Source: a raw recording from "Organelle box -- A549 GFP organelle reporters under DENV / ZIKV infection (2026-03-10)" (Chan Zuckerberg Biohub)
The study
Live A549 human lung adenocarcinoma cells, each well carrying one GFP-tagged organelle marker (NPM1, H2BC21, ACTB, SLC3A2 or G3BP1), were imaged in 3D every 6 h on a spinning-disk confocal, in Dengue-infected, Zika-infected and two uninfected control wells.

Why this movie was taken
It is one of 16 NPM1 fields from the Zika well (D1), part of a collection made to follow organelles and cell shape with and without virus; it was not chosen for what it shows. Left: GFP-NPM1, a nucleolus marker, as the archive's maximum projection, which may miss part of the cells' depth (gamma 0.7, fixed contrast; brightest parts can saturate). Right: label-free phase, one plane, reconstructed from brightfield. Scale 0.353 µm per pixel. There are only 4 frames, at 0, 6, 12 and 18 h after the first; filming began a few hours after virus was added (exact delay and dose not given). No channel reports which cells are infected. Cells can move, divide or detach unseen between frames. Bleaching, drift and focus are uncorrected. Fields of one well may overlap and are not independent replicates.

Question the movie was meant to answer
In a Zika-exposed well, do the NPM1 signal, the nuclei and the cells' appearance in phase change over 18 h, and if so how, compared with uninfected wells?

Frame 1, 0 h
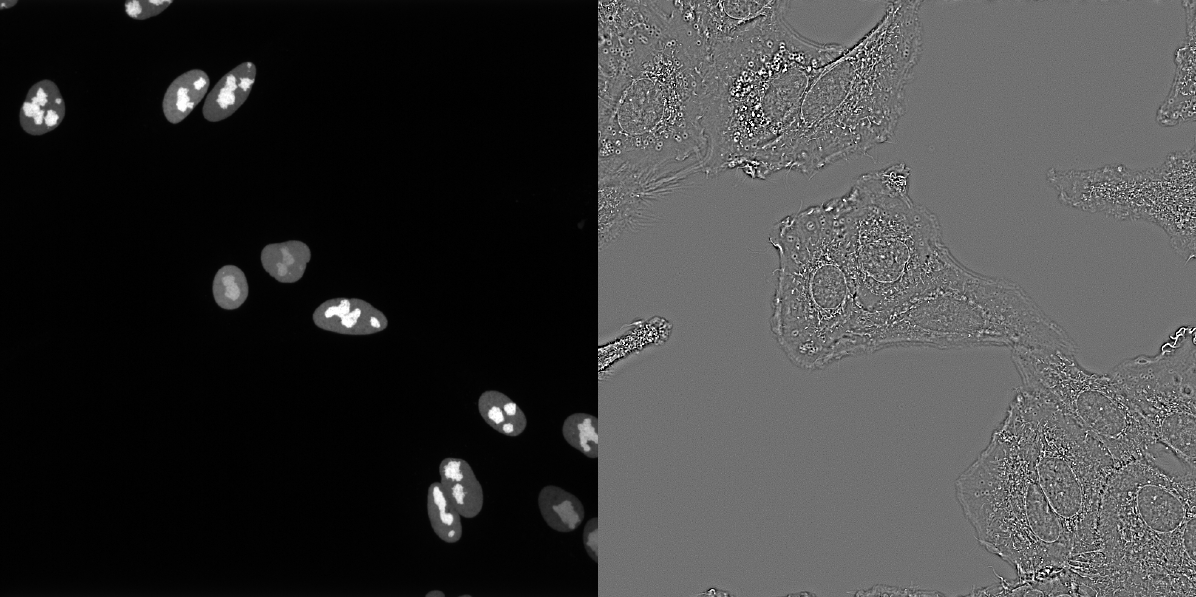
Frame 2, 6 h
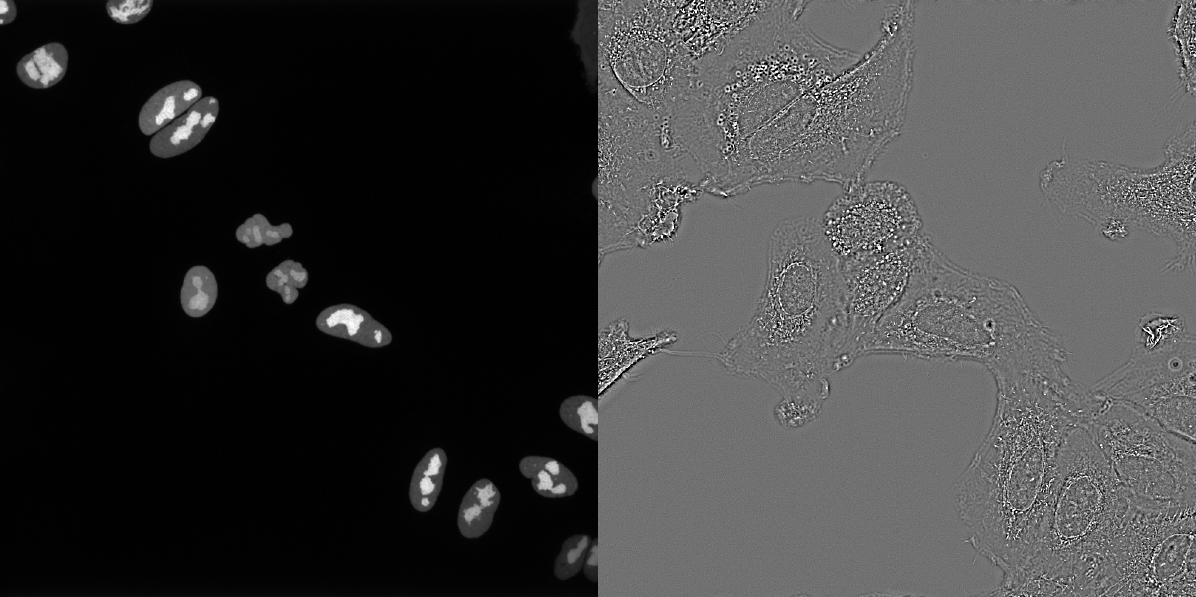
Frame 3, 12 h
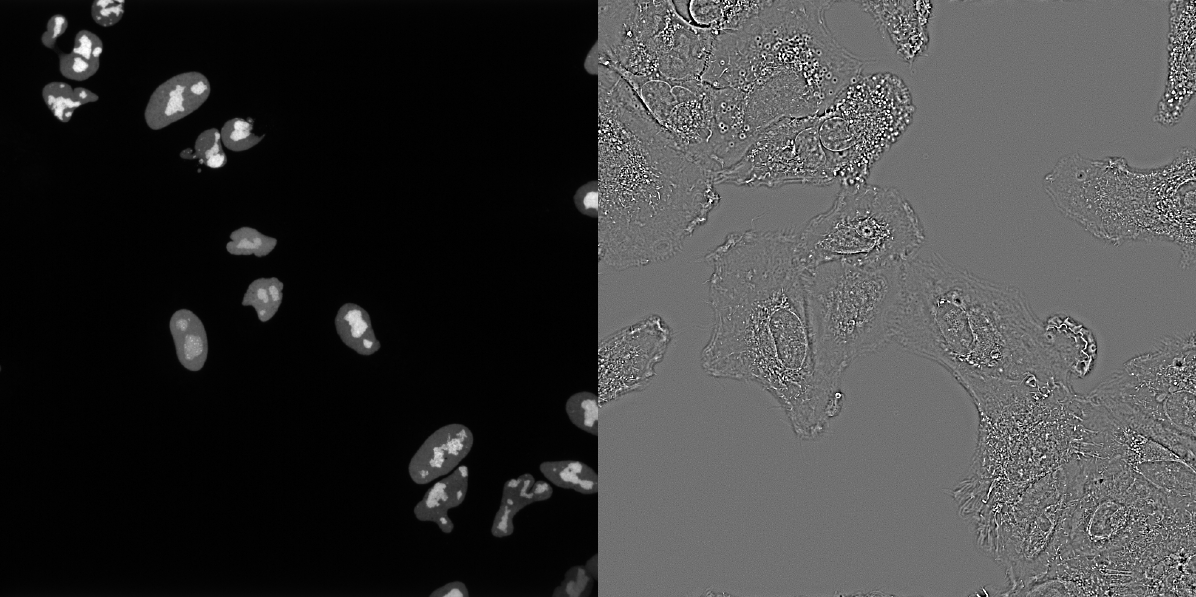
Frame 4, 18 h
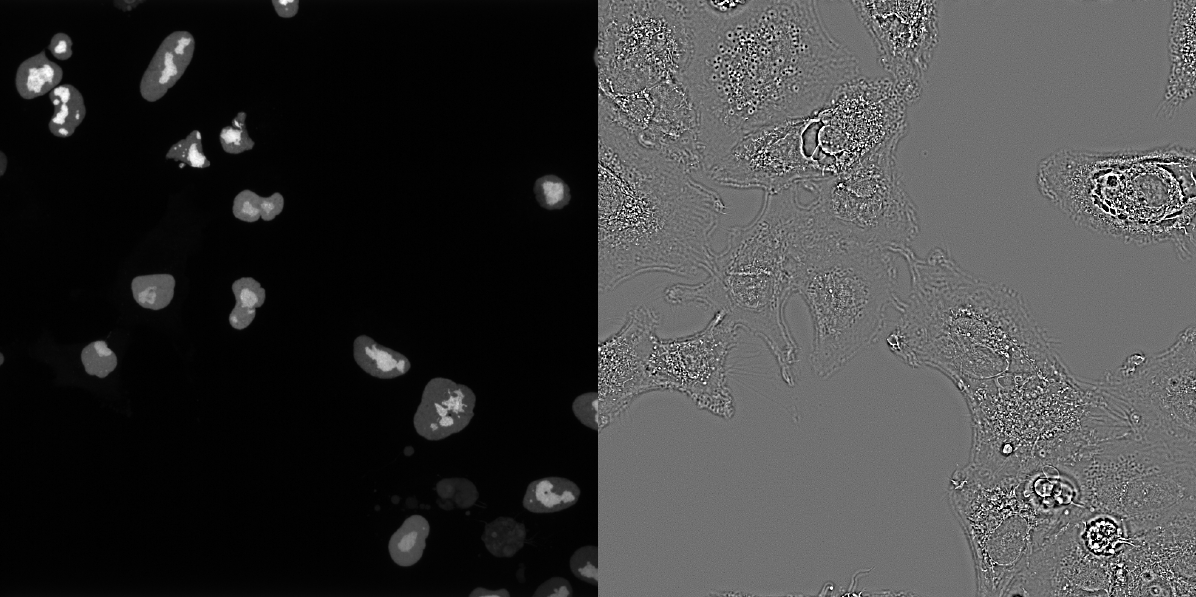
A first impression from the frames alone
Large smooth cavities curving against nuclei: vacuolation or cell-in-cell structure?. Seen: large cavities, some crescent-shaped, newly appear against nuclei in several cells, and the 12 h example is later replaced by a compact NPM1-poor body. At 18 h the right-hand cell has a conspicuous perinuclear set around a nucleus with a bright nucleolus. Established: Zika can cause ER-derived paraptosis-like vacuoles, and entosis also makes crescent vacuoles around an internalised cell. Inference: ER swelling, fused endosomes or macropinosomes, or engulfment of a neighbour or debris. Similar cavities were not matched by eye in controls at 18 h, so this is the phase change most worth testing for virus.

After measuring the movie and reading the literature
Large clear cavities beside nuclei, virus link unproven
Four places in two of three Zika-exposed fields, and none in three uninfected fields, show large smooth cavities beside cell nuclei, but the cells are few, none is known to be infected, and whether every cavity lies inside a cell is untested.

First, what is missing. No infection stain, ER or endosome label, or 3D membrane image exists here, so neither a viral cause nor the membrane source could be tested.

The cavities are visible at all three named places. At 18 h a crescent about 5 µm wide, near the medium's grey level and without GFP, separates the upper pair of nuclei. The top-edge cell has a crescent at 12 h and the right-hand cell is ringed by compartments at 18 h. Two of the three are cut by the image border or were largely outside it earlier, so only the pair's cavity is demonstrably new.

The pair is not a simple vacuolated cell. One nucleus seems to have become two ragged ones by 12 h: their combined GFP (650) resembles the single earlier nucleus (663), and each holds roughly half at 18 h, on display-scaled projection data. The crescent, with a septum, lies between them and may be a cleft between daughters. Gaps between control cells look alike.

The clearest case is elsewhere in the well: in ZIKV_9 one spindle cell, without lumens at 12 h, has two at 18 h flanking its nucleus. ZIKV_15 has only thin dark crescents. Three control fields show no comparable lumen. Strict gallery picks were 6 of 141 Zika tiles and 0 of 175 control tiles, from five structures. Dropping the main field, selected for this finding, leaves 2 of 97, which chance allows. Loose picks were 8 of 141 and 7 of 175. Scoring was not naive, and there is one Zika well.

More evidence against: both cavity fields are the least sharp at 18 h (2.25 and 2.12; controls 2.38-2.61), ZIKV_9 had a small cavity at 0 h, and a control had a small vacuole. The GFP projection cannot create a phase cavity, but it may miss an enclosed nucleus. The single reconstructed phase plane can turn defocus or a tall edge into rims, and cannot say whether a lumen is in, above or between cells.

Entosis is poorly supported. Zika vacuolation is known in neural progenitors and myoblasts; wild-type A549 resisted Zika killing for six days at low dose. I conclude: true vacuoles in the ZIKV_9 cell about 70%, Zika cause about 30%, ER origin about 20%. A naive blind count of every field with infection and membrane labels would settle it.

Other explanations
Intercellular cleft or incomplete cytokinesis (pair), about 45% for that example. For: between two probable sister nuclei, with a septum, and gaps between control cells look alike (un1_7, un2_8 at 12-18 h). Against: lumens within one cell outline in ZIKV_9.
Virus-independent stress, failed mitosis or pre-death swelling, about 45% as the cause. For: ragged pair nuclei with small GFP-positive fragments; the top-edge cell possibly dies; dying or blebbing cells in both cavity fields; in ZIKV_9 a small cavity indents a nucleus already at 0 h; control un1_9 at 0 h has a small dark vacuole and a dark-rimmed nucleus. Against: no large lumen in 3 control fields, a small sample.
Macropinosome or endosome fusion, about 30% as membrane source: near-medium interior fits; no tracer.
Entosis or cell-in-cell, about 6%. For: crescent form. Against: the pair nuclei sit side by side and the ZIKV_9 lumens are empty; no enclosed second GFP body was seen, although the projection may not span the cell.
Optical fringe, defocus or thick-cell edge, about 20% for the right-hand cell and more for the thin ZIKV_15 halos; about 5% for the ZIKV_9 lumens. For: both cavity fields are the least sharp at 18 h; tall control cells and gap edges also have rims.

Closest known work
Nearest opened: PMC9555206, Zika in human neural progenitors, vacuoles in 217 of 247 infected cells; it cites massive vacuolisation and paraptosis-like death in HeLa cells, fibroblasts and astrocytes. Same: vacuoles after Zika exposure. Different: there vacuolation was scored in virus-positive cells and was common; here few, very large lumens in A549, with no antigen. Left as new: only the giant, nucleus-hugging form in A549, if it is viral at all.
PMC7508361 (opened): Zika in human myoblasts, strong vacuolisation by EM at 48 h, paraptosis-like. Different cell type and time.
PMC7349056 (opened): Zika in A549; wild-type confluency unaffected for 6 days at low dose, apoptosis without RIG-I. The passages returned do not mention vacuoles.
PMC5470047 (Monel, EMBO J 2017): tried, not in the open collection; known only through the citing papers.
PMC7697661 (not opened, abstract): numerous vacuoles in Zika-infected neural progenitors.
PMC9267113 (not opened, abstract): drug-induced methuosis-type vacuoles in A549, so A549 can vacuolate without virus.
PMC10907354 (not opened, abstract): entosis, a large vacuole round the inner cell and a crescent host NUCLEUS, which is not a crescent cavity.

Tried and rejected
Automatic detection of large dark phase regions near nuclei recovered the pair and ZIKV_9 lumens but mainly picked cell edges, gaps and blebbing cells. Its area per nucleus goes partly for (18 h Zika 136, 75, 180; controls 48, 85, 21) and partly against a late Zika effect (0 h Zika 54, 162, 167; controls 97, 82, 107), so it was not used as evidence. Loose rim scoring does not discriminate (8/141 against 7/175). A check failed on an array-size error. Entosis was looked for as a second enclosed GFP body and not seen. Repeated frames are excluded: cells differ between frames. Correction to my first version: it gave 6 control picks among the loose ones (there are 7), and called the ZIKV_9 cell isolated (it touches a neighbour).

